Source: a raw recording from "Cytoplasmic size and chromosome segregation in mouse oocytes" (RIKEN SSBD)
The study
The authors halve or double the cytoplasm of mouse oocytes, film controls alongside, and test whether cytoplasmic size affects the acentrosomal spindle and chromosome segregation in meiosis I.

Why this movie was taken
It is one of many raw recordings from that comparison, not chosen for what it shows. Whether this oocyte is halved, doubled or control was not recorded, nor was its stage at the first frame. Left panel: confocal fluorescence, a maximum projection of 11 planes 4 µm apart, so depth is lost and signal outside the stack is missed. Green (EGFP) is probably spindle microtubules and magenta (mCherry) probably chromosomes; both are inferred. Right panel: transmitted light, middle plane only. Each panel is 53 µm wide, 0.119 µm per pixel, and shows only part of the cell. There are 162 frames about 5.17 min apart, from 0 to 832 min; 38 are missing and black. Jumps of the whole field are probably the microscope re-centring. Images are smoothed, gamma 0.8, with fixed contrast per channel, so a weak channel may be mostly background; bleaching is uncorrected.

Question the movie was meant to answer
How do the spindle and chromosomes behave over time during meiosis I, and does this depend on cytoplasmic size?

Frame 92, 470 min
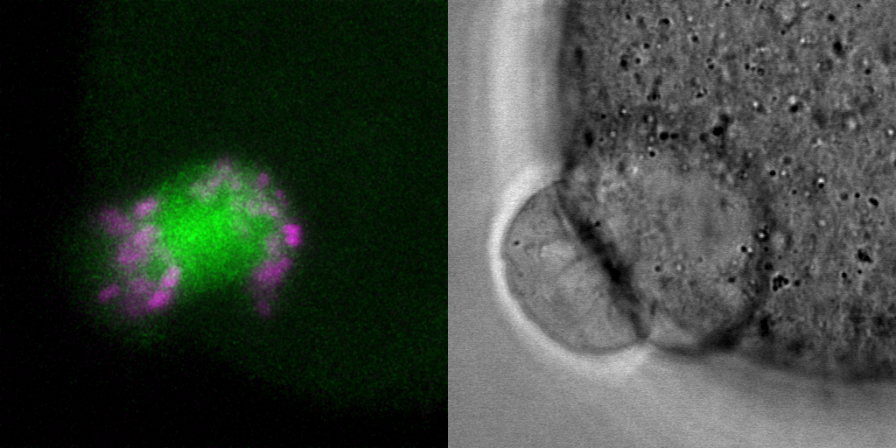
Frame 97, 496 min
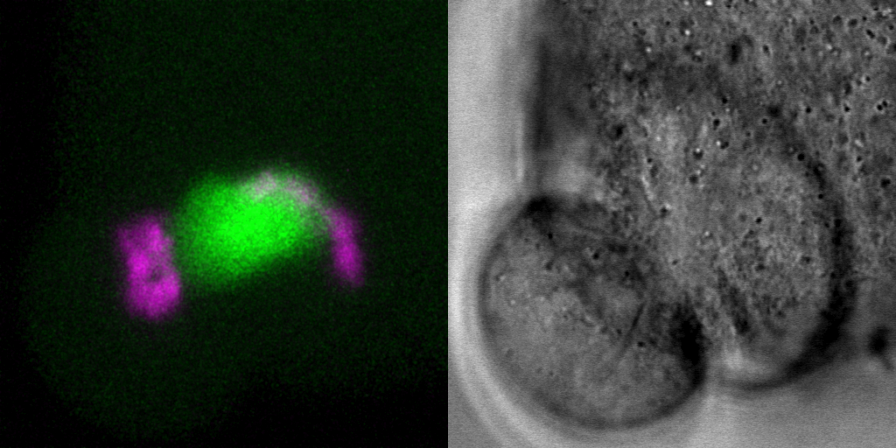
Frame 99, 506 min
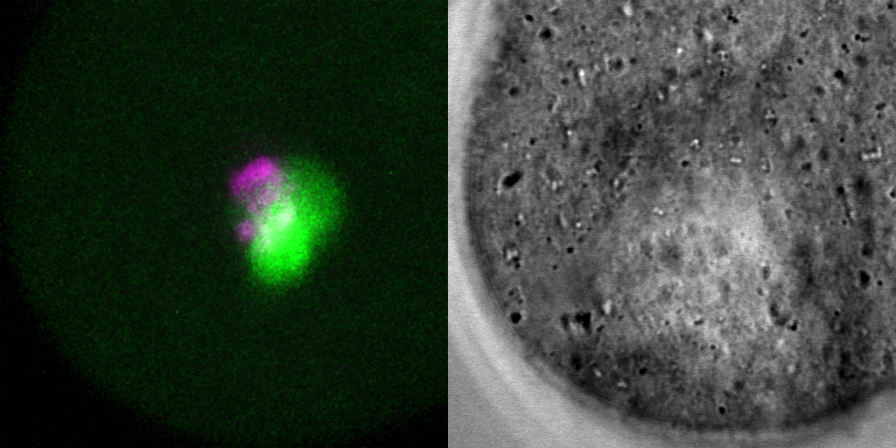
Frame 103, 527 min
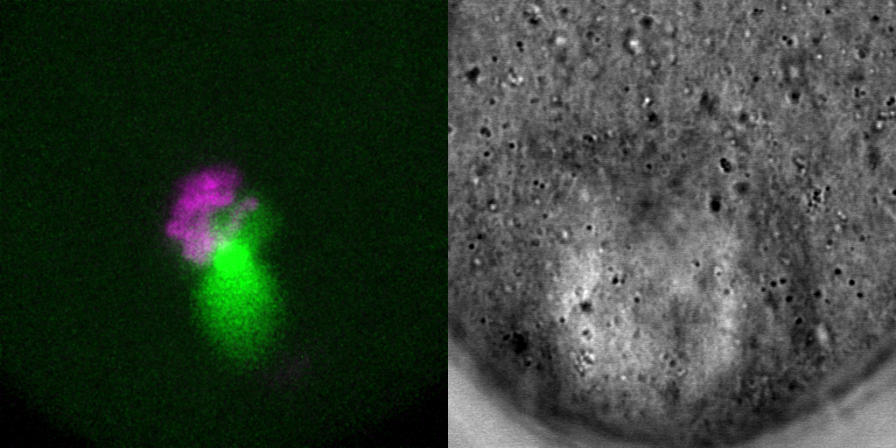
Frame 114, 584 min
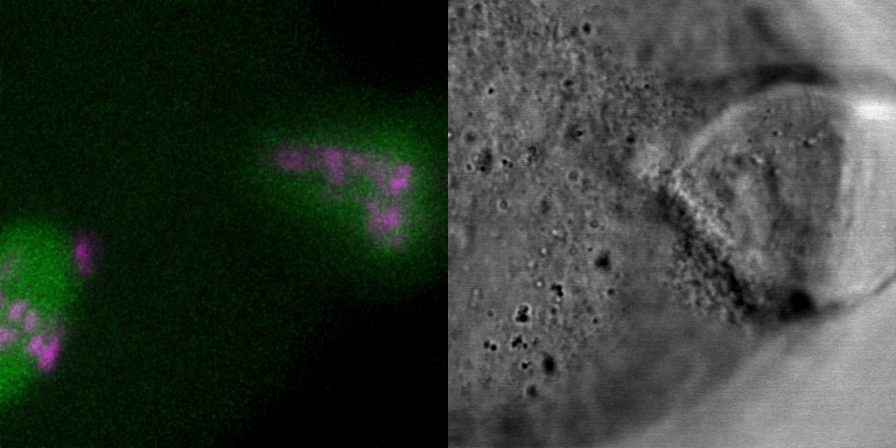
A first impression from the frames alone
Two smooth lobes, one around each homolog set, as if both sets deformed the cell at anaphase. Frames: at 470 min a dark boundary separates two rounded, organelle-poor lobes, one holding each set. At 475 min a sharp kidney-shaped outline with a notch appears. At 496 min the outer lobe is the polar body, and the inner lobe is also rounded with a cleft between them. Only one polar body is seen later. Knowledge: chromosome-derived Ran-GTP can make nearby cortex bulge, and a spindle lying parallel to the cortex can raise two bulges before one is resorbed. Inference: this spindle may have entered anaphase oblique or parallel to the cortex, making a second abortive protrusion that was reabsorbed while the cell rolled. Alternatively the inner lobe is oocyte cytoplasm overlapping in depth or indented by the polar body.

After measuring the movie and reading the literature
Both chromosome sets bulge out as oocyte divides
When this mouse egg cell split its chromosomes, a rounded lobe appeared around each of the two sets, though only one lobe became the small discarded cell; of three other eggs checked, one shows the same thing clearly, one only in part and one not.

The deciding test, a membrane marker in full depth, cannot be run here, and reabsorption of the second lobe was not filmed. Within those limits, the surface appears to bulge at both chromosome sets in 2 of 4 oocytes.

An oocyte divides very unequally: one set leaves in a small polar body and the other stays. In the main movie the cortex is smooth at frame 90 and shows two compartments one frame later. By frame 96 each lobe holds about half the chromosome signal. The inner lobe's edge, where it crosses the oocyte, is far darker than the same curve placed elsewhere in earlier frames (dips of 24.6-44.2 against maxima of 15.3-19.2). The spindle is bowed, ends outward. The outer lobe becomes the polar body; the inner one turns granular and is lost from view when the cell rolls.

One sign fails. The lobes' smooth, organelle-poor look proves nothing, because the spindle zone is just as smooth before any lobe exists. The case rests on the edge and on L11, where two lobes stand off the body in profile at frames 76-80, a set at each. L7 is partial: a lobe near the set that stays empties and persists without chromosomes. L26, a doubled cell, speaks against a general rule: its inner set stays in granular cytoplasm with only an empty bleb.

I hold a real second protrusion in the main movie at about 70%. Cleared cytoplasm or a shadow is the main rival, and one protrusion split by an early furrow cannot be separated at 5-min steps. The lobes are in single-plane transmitted light, so projection did not create them, but which set lies in which lobe could be overlap in depth.

The proposed cause is only partly supported. Before onset L11's spindle was parallel, but L26's was too, and L7's was oblique. The main spindle looks closer to perpendicular in projection, with its tilt unknown. Ran-GTP and actin were not tested. All were possibly micromanipulated cells and the treatment is unknown except for L26, so nothing follows about cytoplasmic size.

The nearest paper opened, PMC8448345, describes two protrusions with one collapsing in meiosis II. For meiosis I, PMC6168559 reports oblique spindles with no pole or one pole protruding. The source paper and an older meiosis I report could not be read. What is left is a meiosis I case of a known kind, plus one oocyte's chromosome-free remnant.

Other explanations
1. The inner lobe is oocyte cytoplasm cleared by the spindle, its dark arc the shadow of an indentation or of the polar body lying above. For: the lobe overlies the oocyte, its rim is blurred and granular at 96-97, and its smoothness is what a spindle zone has anyway. Against: sharp wrinkled edge at 93 and dark dips beyond all displaced arcs; L11 in profile. About 21%.
2. One broad protrusion carrying the whole spindle and split by an early furrow (notch at 93). For: a single dark line divides the compartments at 91-92, and non-perpendicular spindles furrow the nearby cortex early (PMC6168559). Against: in L11 the lobes are already separate at first sight. Not separable at 5-min steps; I count it as about 30% of the 70%.
3. Blebbing from micromanipulation, fusion, a slit zona or light. For: manipulated series; chromosome-free blebs in L7 and L26. Against: in main and L11 each lobe holds a set and appears at anaphase. About 8%.
4. Splice or display fault. The lobes last over 91-93 and 96-97 and agree between panels. About 1%.
Could projection or excerpting make it? The two lobes are in single-plane transmitted light, so the projection did not create them; but assigning a chromosome set to a lobe uses the projection and could be overlap in depth.

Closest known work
Nearest opened: PMC8448345 (passages read), mouse meiosis II: two protrusions arise above the two DNA clusters at anaphase with a furrow between; one becomes the polar body, the other collapses. Same: two lobes, one survivor. Differs: meiosis II, activated eggs, parallel spindle.
PMC6168559 (passages and Fig. 8 section read), mouse meiosis I: non-perpendicular spindles furrow the nearby cortex early; either neither pole protrudes, or one pole anchors and protrudes. Same: stage, oblique spindles. Differs: no case with both poles protruding in the passages read. It cites Elbaz 2010 for a parallel meiosis I spindle that rotates; not found by search.
PMC3179692 (passages read), meiosis II: cap protrusion and unilateral furrow rotate the spindle.
PMC7341875 (passages read), meiosis I: protrusions against bulges; no paired lobes in those passages.
PMC3690527 (abstract only): Cdc42 and polar body protrusion.
Left as new: paired lobes in meiosis I (2 oocytes), and a vacated lobe left chromosome-free (1 oocyte), as far as the passages read show.

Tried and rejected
Organelle-poor texture as evidence for the inner lobe: rejected, since the spindle zone is equally smooth before any lobe. Set-to-set axis before anaphase: clustering split the metaphase plate lengthwise, so it describes the plate. Set-to-outline distances: dropped, the projected outline ignores depth. Following the inner lobe through 99-104: dropped, the bright disc there may be the polar body above or below. Parallel orientation as a sufficient cause: rejected by L26. Hand-drawn outlines and ellipses underlie checks, which mix a projection with a single plane.

